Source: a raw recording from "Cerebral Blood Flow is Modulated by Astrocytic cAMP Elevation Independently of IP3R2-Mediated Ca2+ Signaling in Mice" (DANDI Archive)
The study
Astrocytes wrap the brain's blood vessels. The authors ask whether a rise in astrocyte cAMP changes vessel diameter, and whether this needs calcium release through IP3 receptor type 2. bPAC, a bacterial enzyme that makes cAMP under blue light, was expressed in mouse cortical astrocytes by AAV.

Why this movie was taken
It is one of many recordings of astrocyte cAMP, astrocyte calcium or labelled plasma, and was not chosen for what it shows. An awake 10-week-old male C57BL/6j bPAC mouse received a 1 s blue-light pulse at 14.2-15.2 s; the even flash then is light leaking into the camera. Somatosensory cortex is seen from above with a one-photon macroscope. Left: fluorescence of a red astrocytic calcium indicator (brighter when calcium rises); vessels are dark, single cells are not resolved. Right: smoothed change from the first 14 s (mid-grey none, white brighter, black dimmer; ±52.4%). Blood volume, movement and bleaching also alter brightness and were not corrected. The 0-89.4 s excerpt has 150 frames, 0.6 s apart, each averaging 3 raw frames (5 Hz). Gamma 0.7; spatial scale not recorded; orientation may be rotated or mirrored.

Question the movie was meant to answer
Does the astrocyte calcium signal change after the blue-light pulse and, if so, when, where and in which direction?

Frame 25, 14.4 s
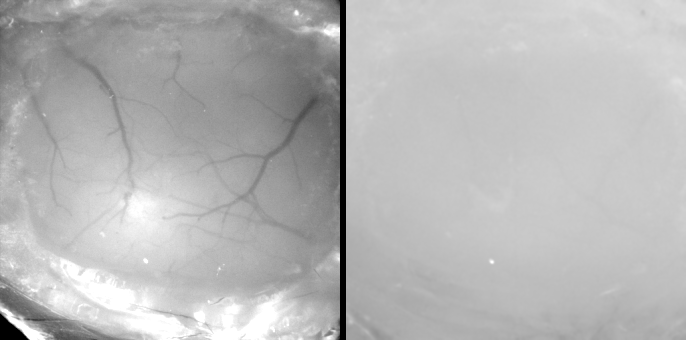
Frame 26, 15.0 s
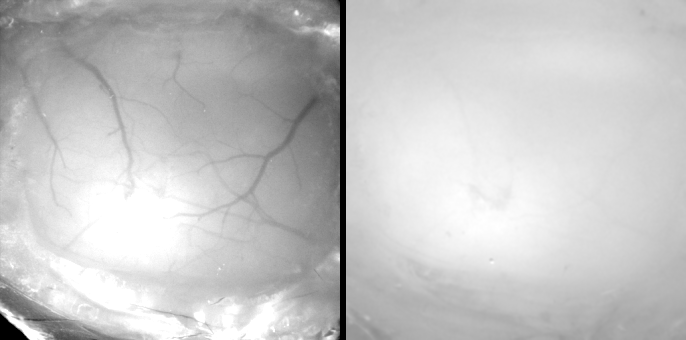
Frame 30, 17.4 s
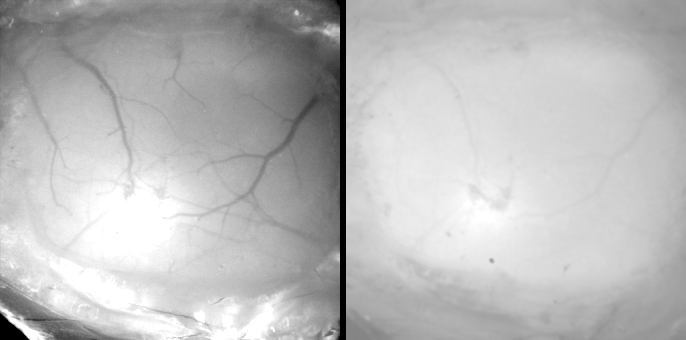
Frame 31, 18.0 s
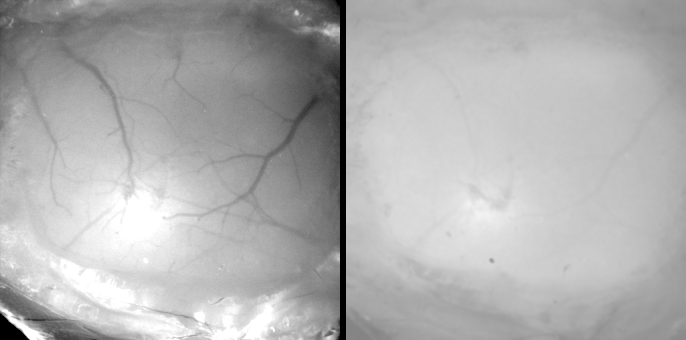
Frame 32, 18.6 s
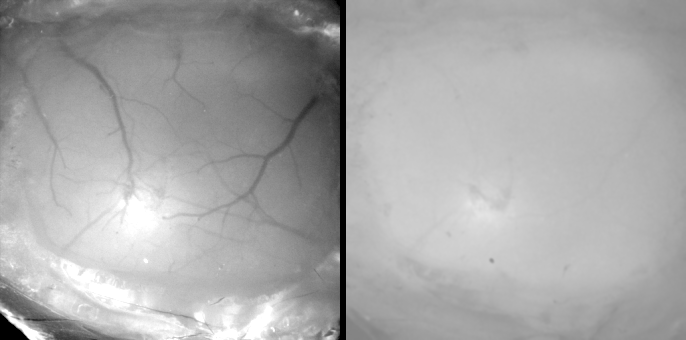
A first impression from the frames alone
Astrocyte signal keeps growing in the dark, and the outer cortex peaks one frame later than the centre. Seen: after the leak ends, the far side goes from about 27% to 30% and the upper margin from 23% to 29%. The central cortex is highest at 16.2 s and the outer cortex at 16.8 s. Known: blue-light brightening measured in R-GECO1 fades with a sub-second half-life, so growth after the light fits it poorly. Inference: astrocyte calcium is probably still being released after the pulse. A lower light dose or less bPAC at the edge would delay the threshold for release; a signal spreading from the centre, or noradrenaline, could also do it. The difference is only one frame, and scattered light contributes at the margins.

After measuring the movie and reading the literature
Astrocyte calcium signal keeps rising after light ends
After a short blue flash switched on a cAMP-making enzyme in mouse astrocytes, the calcium-indicator signal kept rising in the dark in six of six recordings (beyond every spontaneous step in four), while the later peak at the outer cortex was about a third of a second and absent when the same mouse was given the same pulse again.

No movie without bPAC, without IP3R2 or with the indicator alone was available, so cause and mechanism are untested. What can be tested is whether the signal grows after the light and whether the edge is late.

It does grow. When the pulse ends, a dim patch of skull falls to its dark level by frame 27, and from that frame the cortex brightens in six of six movies. In four the step exceeds all 111 spontaneous steps; in this movie three, and in rec_16130054 five, spontaneous steps are as large. The strongest case is one recording of the same mouse under anaesthesia with a 200 ms pulse: 4.5% shortly after the light, then a climb to 40% about three seconds after it, over a baseline varying by 0.2%. Photoswitching of red indicators by blue light is highest at light-off and decays over about a second, so it cannot give that. A delayed astrocyte calcium rise is the best reading; that cAMP drives it is inferred. In awake mice a startle response may add to it.

The edge delay is weaker than described. Over the whole field it approaches one frame, but the latest pixels are the window margin. In cortex alone it is 0.56 frame, a third of a second. The centre is clipped just when it should peak, and a one-frame bump at frame 29, strongest at the upper margin and accompanied by a tiny shift, sharpens the edge peak. Among five other movies the near-to-far gap is 0.34 and 0.41 frame in two, 0.16 and 0.18 in two, and 0.02 in the repeat of the same pulse in the same mouse. In the anaesthetised movie the cortical rise begins almost together (half-rise differs by 0.06 s); only peak and decay differ. That argues against a delayed threshold for release and against a wave. Slower kinetics under weaker light, prompt photoswitching added at the centre, and clipping or scatter all remain possible. Averaging raw frames to 0.6 s cannot create the growth, but leaves the lag below one frame.

The kind of result is known. With an optogenetic Gq receptor, one second of light already gives astrocyte calcium that starts seconds later, sooner with more light (PMC8019746). What is left is bPAC as the trigger, which the unread source paper probably plots. The useful next step is 5 Hz unclipped data with short pulses, an irradiance map and indicator-only mice.

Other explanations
1. Prompt photoswitching added to a calcium rise (about 30% for the lag; below 5% for all the growth). For: known for mApple-based red indicators, though this indicator is not named; in a simulation through the same 3-frame averaging a prompt part lowers f30/f28 from 0.789 to 0.69-0.77, as large as the near-far difference seen. Against: a 0.41-frame peak gap persists with the 200 ms pulse, where frame 26 is only 1.6-6.4%. The simulation's fitted peak times broke down and are not used.
2. Frame-29 bump, clipping, scattered light and margin (about 25% for the lag). For: shrinks from 0.9 to 0.56 frame in cortex, no repeat in rec_16129999. Against: f30/f28 difference survives without frame 29.
3. Spread from the centre (about 5%). Against: cortex half-rise differs by only 0.06 s in the best movie. Spatial scale is unknown.
4. Noradrenaline or startle to the flash: possible contributor in all five awake movies, not excluded; 10-15% as main cause there. Against: the largest rise is under ketamine-xylazine, but that is one movie.
5. Blood-volume change: a rise of this size and sign is unlikely (inference, not measured).
6. Residual leak: rejected in main (skull corner).
7. Averaging or excerpting: cannot create a 3 s rise; averaging to 0.6 s makes a one-frame lag unresolvable directly, and the display scaling clips the centre, so it could shape the lag. Excerpting adds nothing.

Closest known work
PMC8019746 (passages opened): nearest. 1 s blue light on cortical astrocytes with an optogenetic Gq receptor gave calcium rises starting 5.71 s after light onset at 0.1 mW and 2.76 s at 1 mW, rise time 4.9 s, with later rises in non-expressing neighbours. So growth in the dark and a shorter delay with more light are published. Left as new: only that bPAC/cAMP is the trigger and a coarse, inconsistent centre-to-edge peak difference.
PMC10487464 (passages opened): Opto-Gq, 1 s light, about 30 s astrocyte calcium elevation; Gq, not cAMP.
PMC4169180 (passages opened): cultured astrocytes; proposes a cAMP-EPAC-phospholipase C link to calcium; no bPAC result seen.
PMC4468581 (passages opened): ChR2 in astrocytes; blood-flow onset later with distance; flow, not calcium.
PMC12554215 (passages opened): red-light cyclase in cortical astrocytes; plasticity and blood flow; no calcium time map in the passages read.
PMC3586699 (passages opened), PMC13167472 (passages opened): blue-light photoswitching of red indicators.
PMC5544736 (passages opened): bPAC with a red cAMP indicator in HeLa cells.
PMC6981284 (abstract only): astrocyte calcium and cAMP in behaving mice.

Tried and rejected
Residual leak (skull corner). Drift: at most 0.14 px in main, but up to 0.7 px in rec_16130047, whose peak times are not trusted. Growth as a copy of spontaneous brightenings (correlations -0.13 and -0.41). A fixed optical or processing lag (spontaneous step correlation 0.98 at zero lag in main, 0.53/0.51 at one frame either way). Reading the centre from the left panel: also saturated (724 core pixels unclipped). Reading the whole-field half-rise gradient of the 200 ms movie as a delayed onset: withdrawn, it nearly disappears in cortex. Simulated peak times: the parabola failed when the maximum lay at the first dark frame, so only f30/f28 is used.

